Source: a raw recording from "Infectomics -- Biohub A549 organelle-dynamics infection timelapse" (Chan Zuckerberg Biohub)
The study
Live human lung adenocarcinoma A549 cells carrying fluorescent reporters were imaged in 3D over time on Mantis, a combined label-free and light-sheet microscope. With this marker pair, three conditions were filmed, 81 fields each: uninfected (no virus or vehicle), dengue virus MOI 5, and Zika virus MOI 5.

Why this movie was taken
It is one field of the Zika MOI 5 well, from a collection made to follow cell and organelle dynamics during infection; it was not chosen for what it shows. Left panel: CAAX-mScarlet, plasma membrane (green), and H2B-IFP, nucleus (magenta). Right panel: label-free phase of the same field, one plane. No channel reports which cells are infected. 11 frames, 120 min apart, from 5 h to 25 h after infection (taking the archive's 'hours post perturbation' as the first frame); 0.260 µm per pixel. Fluorescence is a projection that may not span the cells' whole depth, shown with gamma 0.7 and fixed contrast; the brightest parts can saturate. Bleaching, drift and focus are uncorrected. Cells cannot be followed between the 2 h steps. Fields of one well may overlap, so they are not independent replicates.

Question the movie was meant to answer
Do cell shape, plasma membrane, nuclei and phase appearance change between 5 and 25 h after Zika virus is added, and if so, how and when?

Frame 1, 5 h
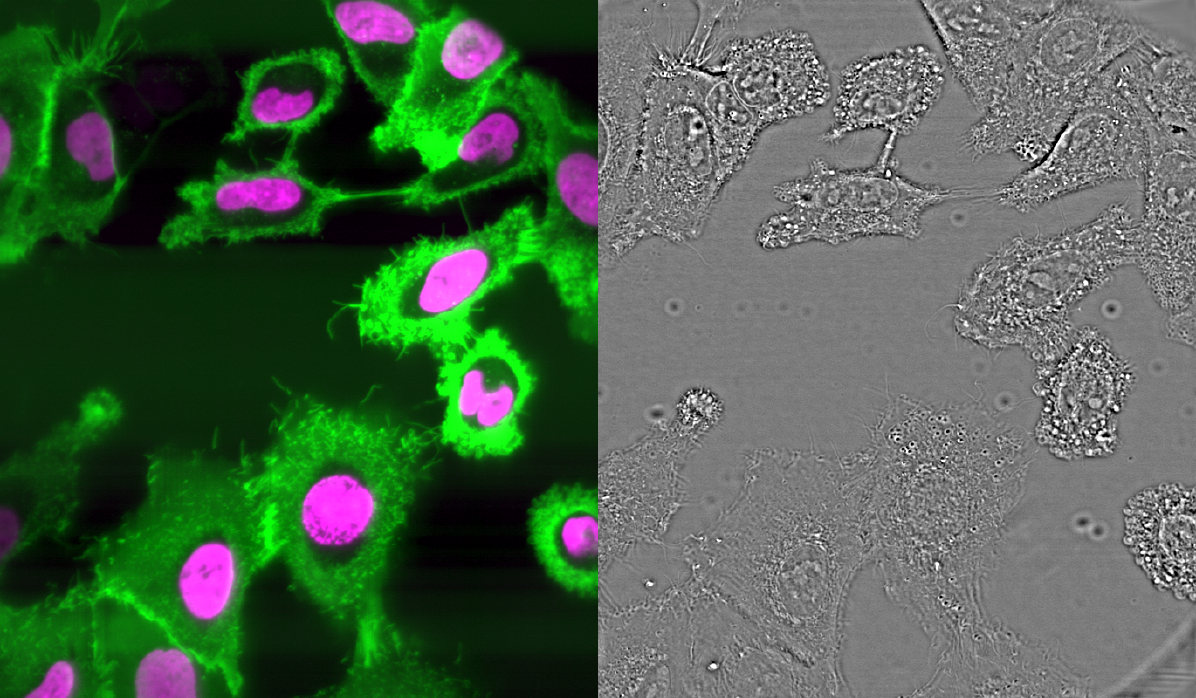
These are A549 lung epithelial cells, which normally spread on the substrate, crawl with actin-driven protrusions and divide. CAAX-mScarlet is lipid-anchored mainly to the inner face of the plasma membrane, so it outlines cell shape, while H2B-IFP marks chromatin; phase adds organelles, vesicles and nucleoli. In other work, Zika enters by endocytosis, fuses in acidified endosomes, then translates and copies its RNA on ER membranes that it gathers beside the nucleus (PMC10754076). Such rearrangement might indent nuclei, and some infected cells later vacuolate or die. The film asks whether such changes emerge here; at MOI 5 most cells probably meet virus, but none can be called infected.

At 5 h, when viral RNA and protein production is probably just building, the population looks viable and is still cycling. Broad, flat cells carry many microvilli-like projections and filopodia, and thin membrane processes link neighbours across open substrate. Most nuclei are smooth and interphase, but one flat cell, which also holds a cluster of round vesicles, is probably in late prophase: its nucleus is large, round and bright, its chromatin breaks into coarse threads at the rim, and phase shows no clear nucleoli. Other cells already differ: several are compact and granular in phase, and at least two have notched nuclei. With no earlier frame, these may be ordinary A549 variation, incomplete spreading or early stress, so they form the baseline rather than evidence of infection.

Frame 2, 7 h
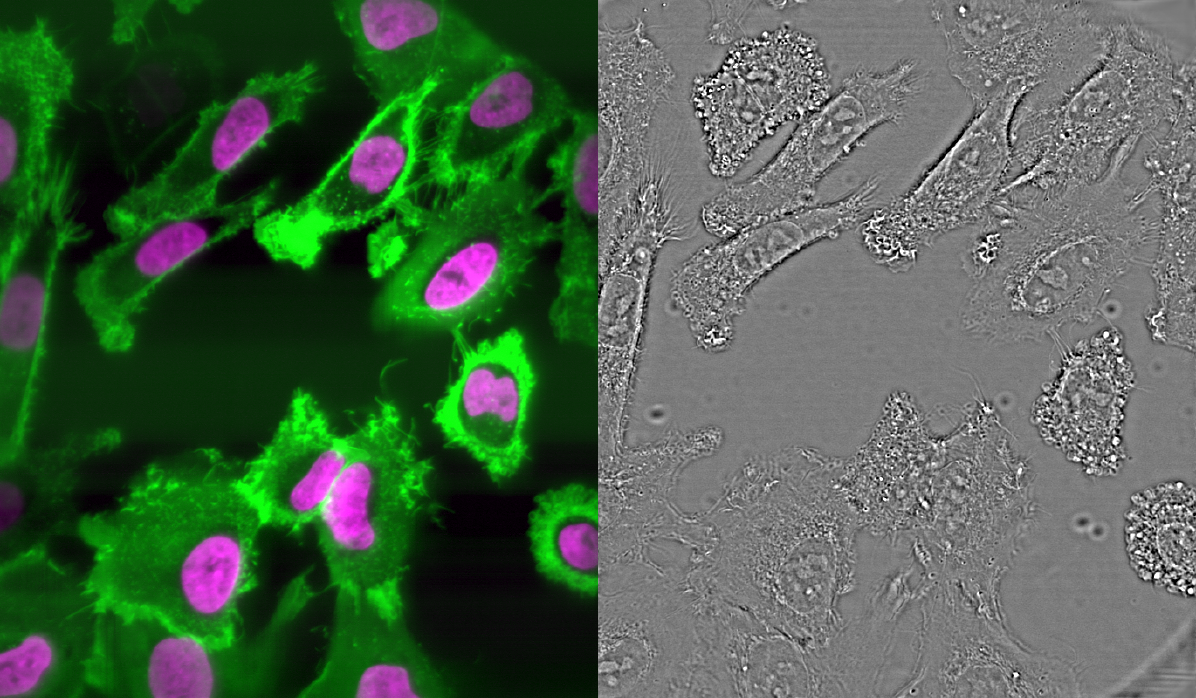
The cells are actively remodelling their adhesions and shape, which argues against a general collapse at 7 h. The upper cells have become elongated and polarised, with filopodia at one end and often a blunt, membrane-rich end opposite, and the earlier thin links are no longer evident. Actin and adhesion turnover probably drives this. A small CAAX-rich piece without a nucleus may be a retraction remnant or a shed fragment.

The cell with the bright oval nucleus has probably flattened: its membrane is now thinner and smoother, and phase shows a broad, less granular body. That favours incomplete spreading over progressive stress for at least some compact cells. Its neighbour stays compact and granular with a notched nucleus.

The flat, vesicle-bearing cell has very probably divided. Two smooth nuclei now sit side by side where its condensed, round nucleus lay, with a bright new membrane boundary between them and about as much H2B together as that nucleus held. Chromatin has decondensed and the daughters are already respreading, so at least one cell completed mitosis and cytokinesis after virus was added. The vesicle cluster is no longer distinct, so it shows no progressive vacuolation. Nothing here is specific to Zika.

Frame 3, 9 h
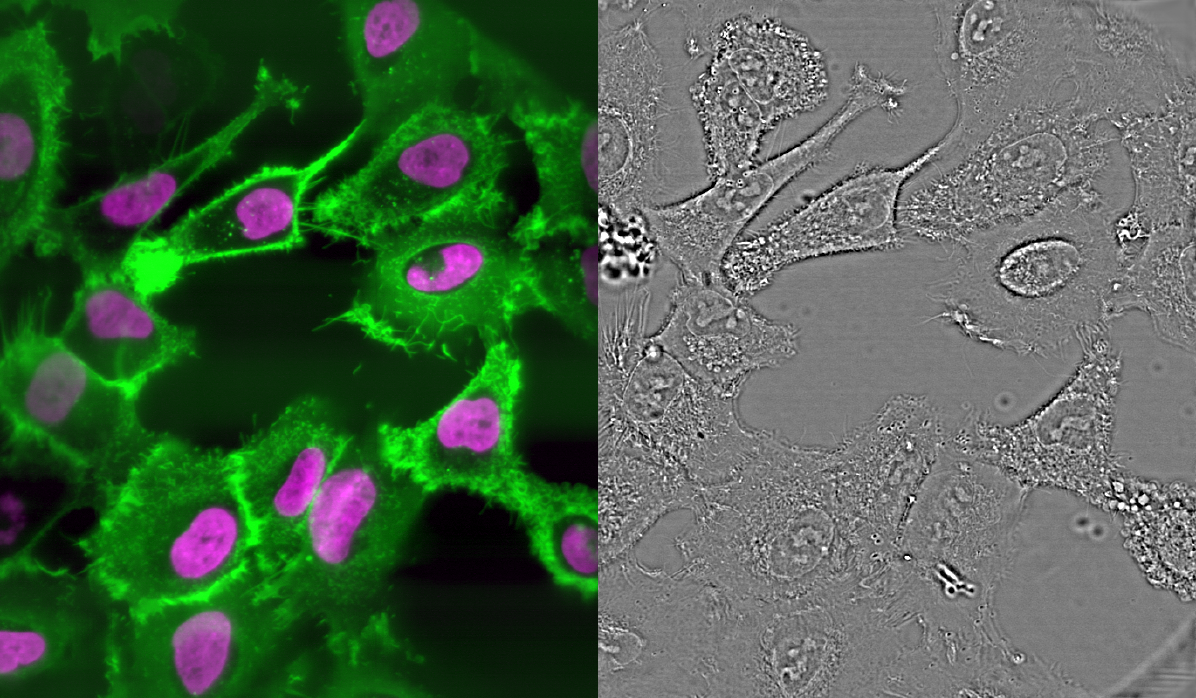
The cells are mostly spreading and making contacts, so crawling and adhesion still dominate at 9 h. The compact cell with the notched nucleus has stretched out and now reaches its neighbours. The paired daughter cells have lost much of their spiky, granular surface as they flattened, and membrane persists between their nuclei. This again favours reversible shape change over progressive stress. The slender upper cell keeps its membrane-rich end while filopodia bridge toward a neighbour; its perinuclear CAAX spots, already present at 7 h, are probably endosomal or Golgi membrane.

Another cell may be dividing: at the left edge a faint nucleus shows its H2B as a lobed ring around a hollow centre, which fits a prometaphase rosette. Nearby, a strongly refractile, H2B-poor body has appeared at the field edge, probably a dead-cell remnant or debris.

The clearest interphase nuclear change is in the flat cell with the bright nucleus. A large H2B-poor bay containing a few CAAX spots now lies within a sharply outlined oval in phase. Cytoplasm or remodelled membranes may be indenting the nucleus, but a large nucleolus, overlap in projection or unrelated nuclear deformation could also explain it. As a single cell, it does not establish infection.

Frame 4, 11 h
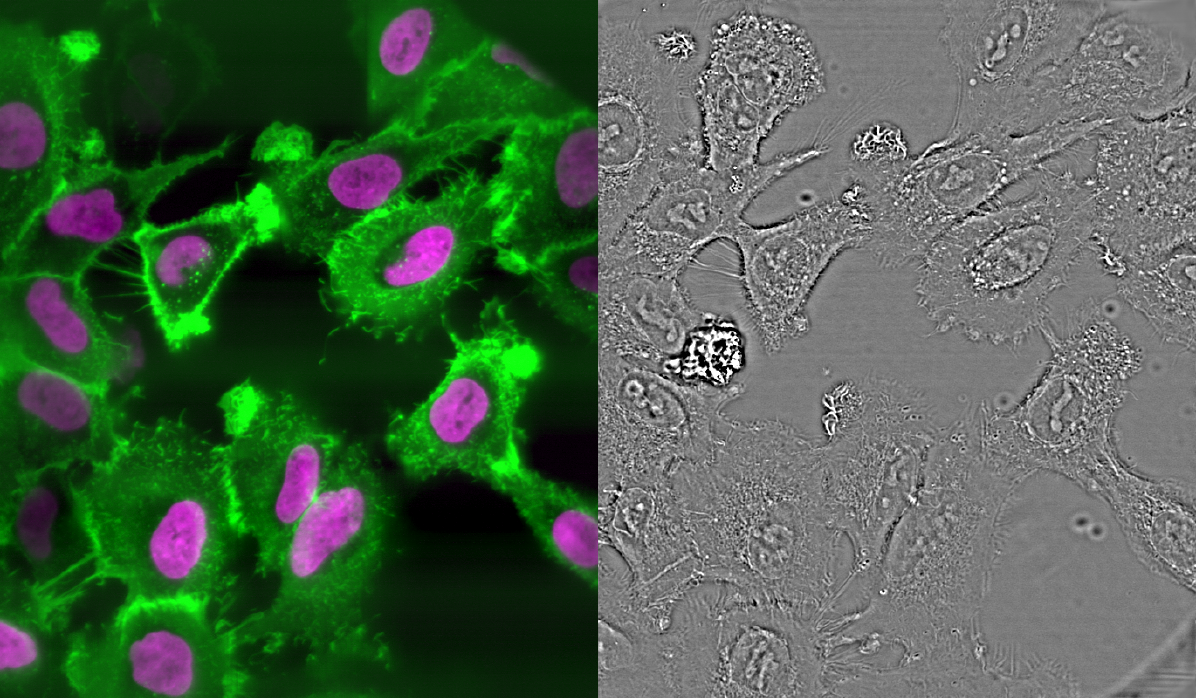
Several cells now gather membrane into dense, ruffled tufts at their edges. These are CAAX-rich, lack H2B and look coarse in phase, appearing on the paired cells, the formerly notched cell and others. Actin-driven ruffling or retracting edges seem likeliest; blebbing or early stress is possible, but the cells remain spread and attached. The formerly slender cell has shortened into a triangle with tufts at two corners, and fine fibres link it to a neighbour, so its polarity was transient.

Nuclear shape is also changing in both directions. The compact cell's notched nucleus is now a smoother oval, so that notch was reversible. The bright nucleus keeps an H2B-poor recess with CAAX spots, now open along one side, which favours indentation from the cytoplasm over a large nucleolus. The triangular cell has acquired a similar notch beside clustered CAAX spots, probably perinuclear endosomes or Golgi. Zika-remodelled membrane could contribute, but ordinary organelle crowding and shape change could too.

One body beside the left-hand cells is probably already dead: it is strongly refractile, has no CAAX outline of a spread cell and holds only faint, patchy H2B. It may be the body seen at the field edge at 9 h, so it need not have died here. The attached cells show no general collapse or vacuolation.

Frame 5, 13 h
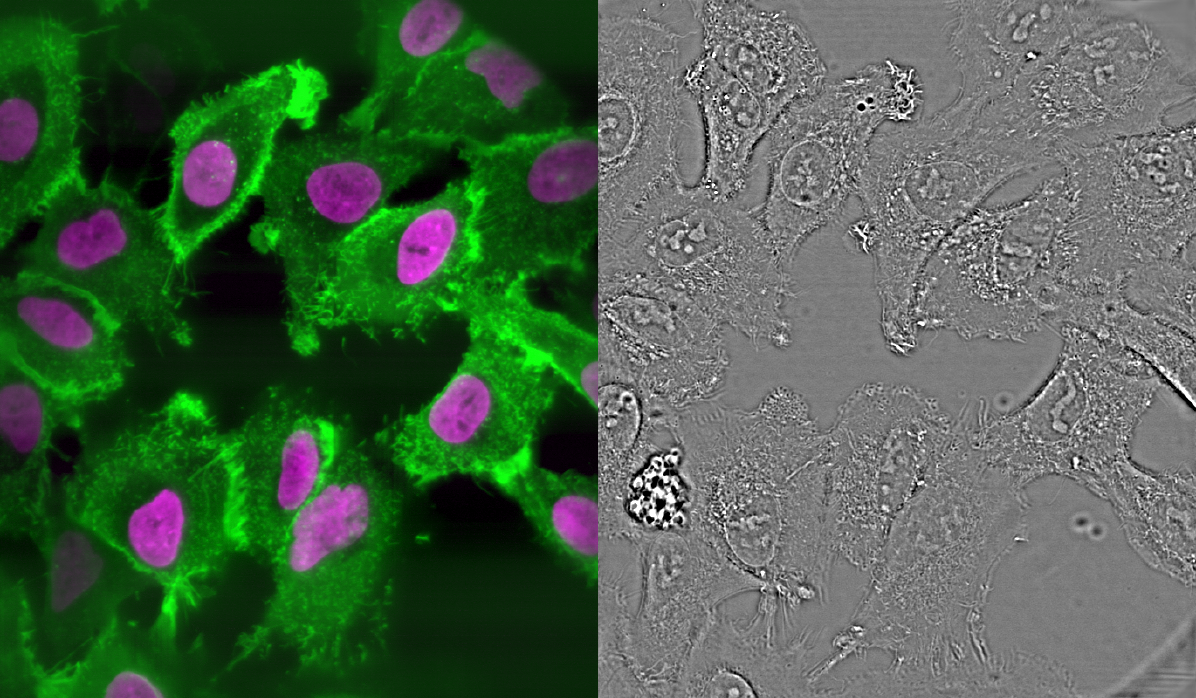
The cells are still crawling and respreading, and the most striking nuclear deformations have reversed. The bright nucleus has lost its H2B-poor bay and is now a smooth oval with small dark gaps, probably nucleoli. The triangular cell has apparently moved and become lens-shaped, with trailing fibres at one end; its nucleus is also smooth, though CAAX spots remain over one edge. Such recovery favours transient pressure from organelles or the cytoskeleton over a stable viral inclusion, without excluding infection. Other nuclei remain irregular: the larger paired nucleus is lobed, and a neighbouring cell's nucleus is newly notched.

Membrane tufts also turn over. Several have shrunk or dispersed, while the mid-field flat cell has extended a new lobe with a ruffled tip. This supports ruffling or edge retraction over progressive blebbing.

In phase, a refractile, vesicle-packed body lies over the cells at the left, with little matching fluorescence. A similar body was nearby at 11 h, so it is probably loose debris or a dead-cell remnant; the attached cells show no widespread vacuolation.

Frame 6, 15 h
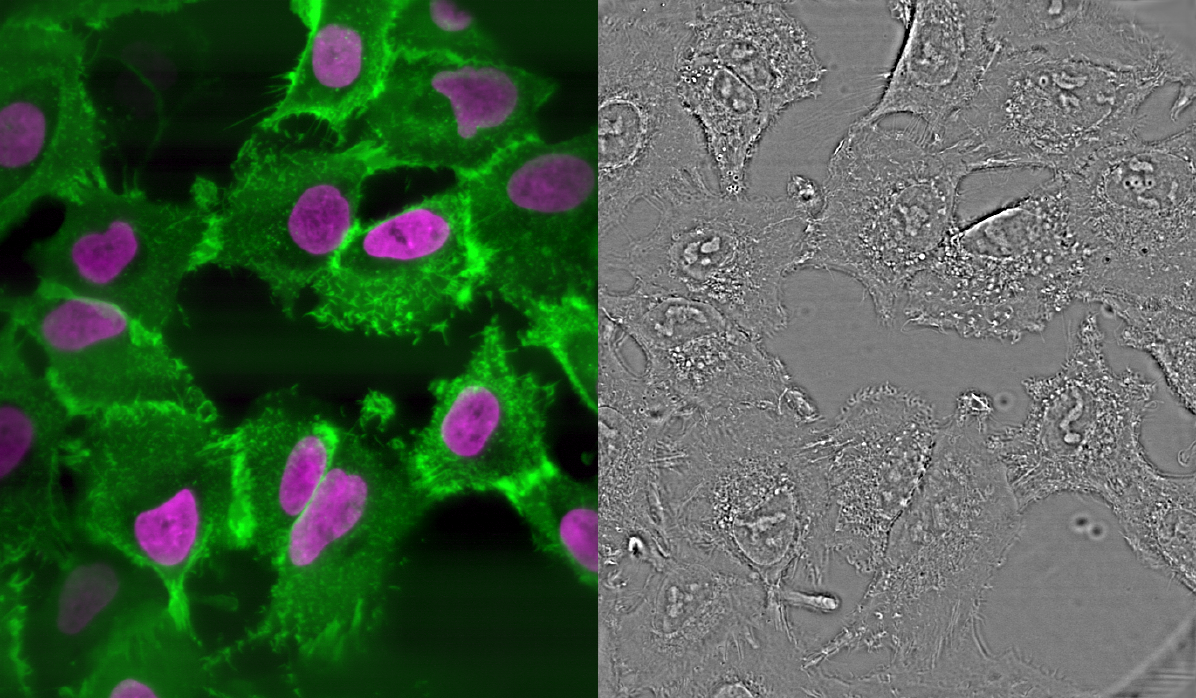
The cells are still trading territory, so adhesion and motility remain intact at 15 h. The lens-shaped cell has left its place and is probably the one now higher up, tethered behind by fine retraction fibres. The mid-field flat cell has spread into the vacated ground and touches its left neighbour.

The bright-nucleus cell has instead pulled in one edge, opening a gap. Its nucleus has turned and elongated along that edge, while curved microvilli-like projections crowd the opposite margin. Edge tension could be reorienting the nucleus. The cell at lower right has also narrowed and become spiky, which could be contraction or ordinary migration.

Nuclear deformation is still local: one upper-right nucleus, already indented at 13 h, stays lobed with a long concave side, while the bright nucleus remains without its bay. Pressure from viral membranes is possible, but so is cytoskeletal force. The vesicle-packed body has gone from its former place, supporting loose debris. Phase granules cluster near several nuclei, without widespread vacuolation.

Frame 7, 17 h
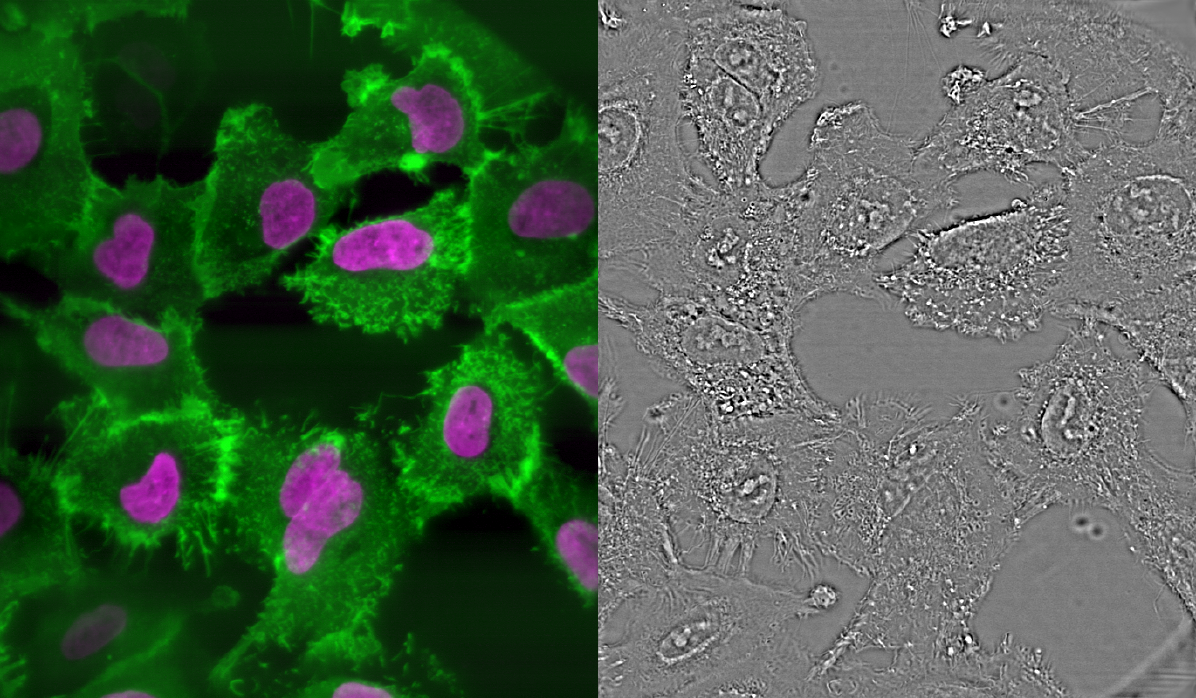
Several cells are now pulling inward while others respread, so contractility is shifting locally without general collapse. The bright-nucleus cell has withdrawn from its left neighbour and become compact and densely covered in projections, probably excess surface membrane folded up as its footprint shrinks. The lower-left cell has drawn in its tail, leaving retraction fibres, a ruffled rim and perhaps a small shed remnant; its nucleus is now kidney-shaped. By contrast, the spiky cell at lower right has broadened again, so its narrowing was transient.

The paired nuclei now overlap, and the membrane line between them is mostly lost. One cell probably slid over the other, tilting their boundary out of edge-on view; fusion is possible but unproven.

In phase, coarse granules have become denser in the two stacked cells at left, without matching CAAX structures. Endolysosomes, lipid droplets or early virus-related stress could contribute, but their nuclei remain intact. This is worth following, though not evidence of infection.

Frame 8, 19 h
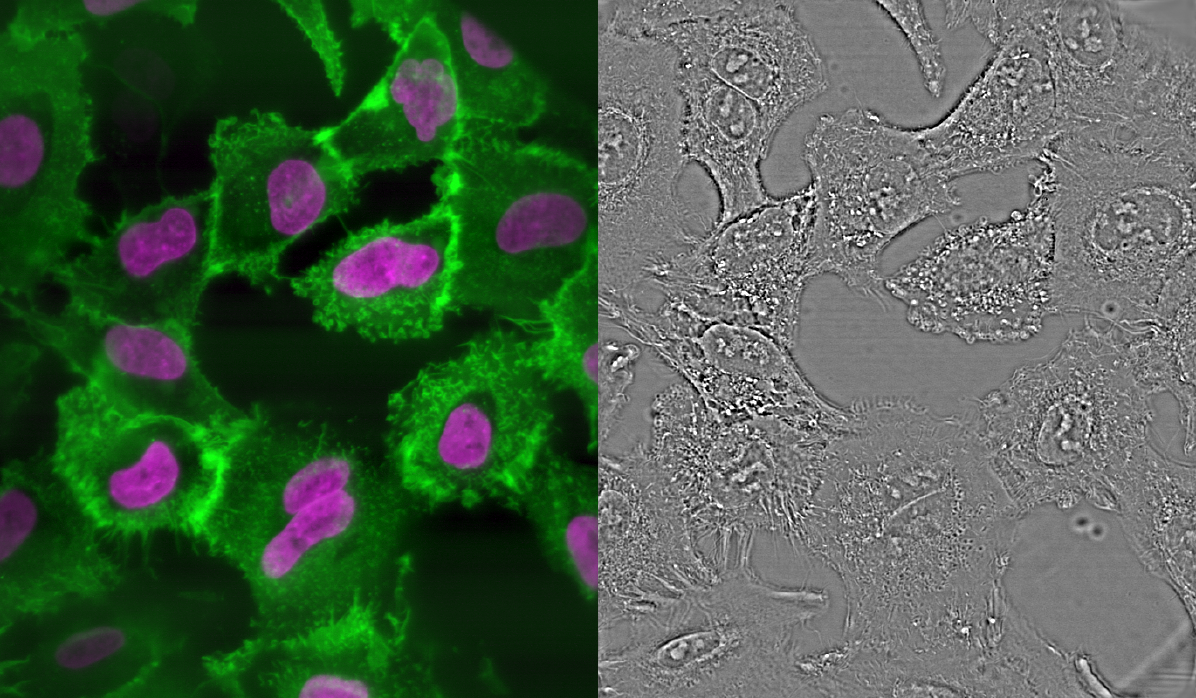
Several cells are contracting and rearranging surface membrane, while nearby cells keep smooth, spread edges. The bright-nucleus cell stays compact, but its finger-like projections have partly given way to small rounded, ring-like CAAX profiles, and phase shows a coarser body. Small blebs or swollen, curled microvilli are plausible; early stress is possible, though the cell remains attached. Its nucleus is more clearly pinched into two unequal lobes without chromatin condensation, so deformation has returned in another form. The upper cell beside it shows the most irregular nucleus: already lobed at 17 h, it now carries several rounded buds, still with uncondensed H2B.

The lower-left and lower-right cells carry dense CAAX-rich rims around dimmer perinuclear zones. Organelles, including virus-remodelled ER, could fill those zones, but cell thickening beyond the projected depth could also make them look empty.

The paired nuclei remain distinct, with a sharp line between them in phase but no restored CAAX boundary; close overlap of the two daughters fits best, and late re-fusion into one binucleate cell is possible. Small round vesicles are visible in phase nearby. The left stacked cells keep their coarse granules, so that change persists, but their nuclei remain intact and infection remains unproven.

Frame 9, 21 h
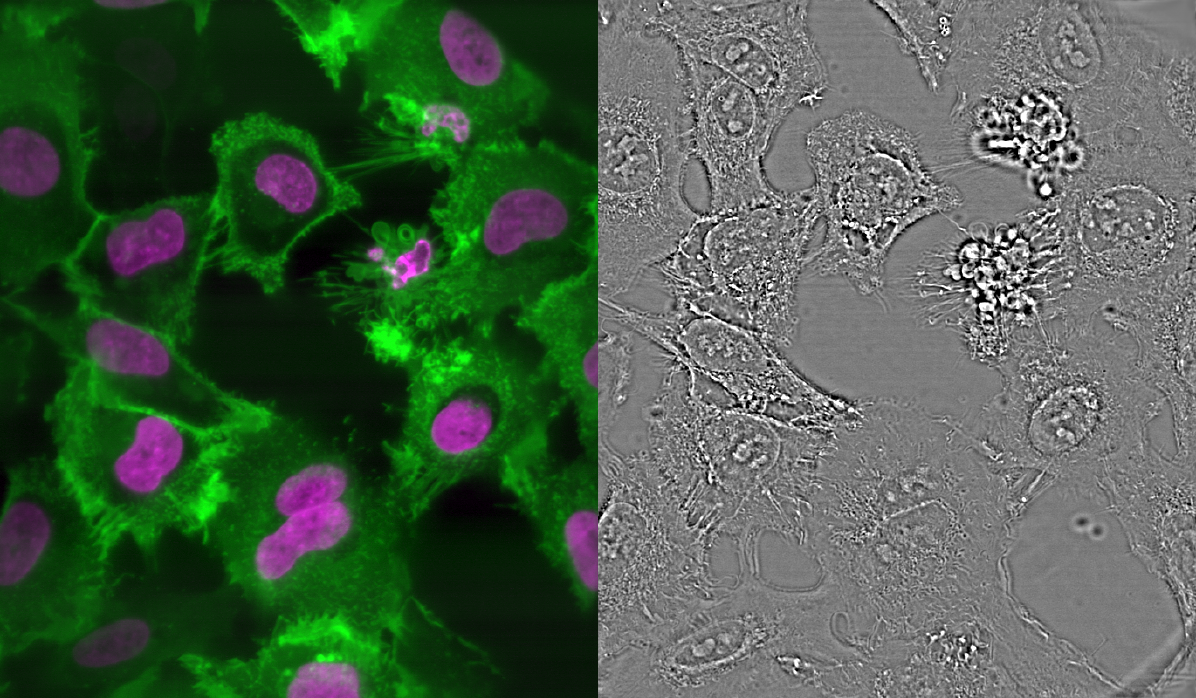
Two neighbouring cells have died within this interval, most likely by apoptosis: the compact bright-nucleus cell and the upper cell whose nucleus was already lobed and budded at 19 h. Each has collapsed into a cluster of refractile blebs, leaving retraction fibres on the substrate. Their H2B is now in small, irregular pieces with bright rims around H2B-poor holes, which fits chromatin condensation and nuclear breakdown rather than mitosis. Caspase-driven contraction and membrane detachment from the cortex probably produce the CAAX-lined blebs. Contraction, rounded projections and nuclear distortion at 17 to 19 h now look more like a prelude to death than reversible remodelling in these two cells.

In other work, Zika kills A549 cells by apoptosis mainly when their RIG-I defence is removed, while unmodified cells given a low dose largely survive for days (PMC7349056). Infection is therefore only one candidate here; spontaneous death or light stress remains possible.

The survivors still respond: the right-hand neighbour extends a ruffled edge toward the dying cells, while the mid-field cell has narrowed, with an indented nucleus beside a CAAX-poor zone. The left stacked cells stay granular and keep intact nuclei, so coarse granules alone have not led to death.

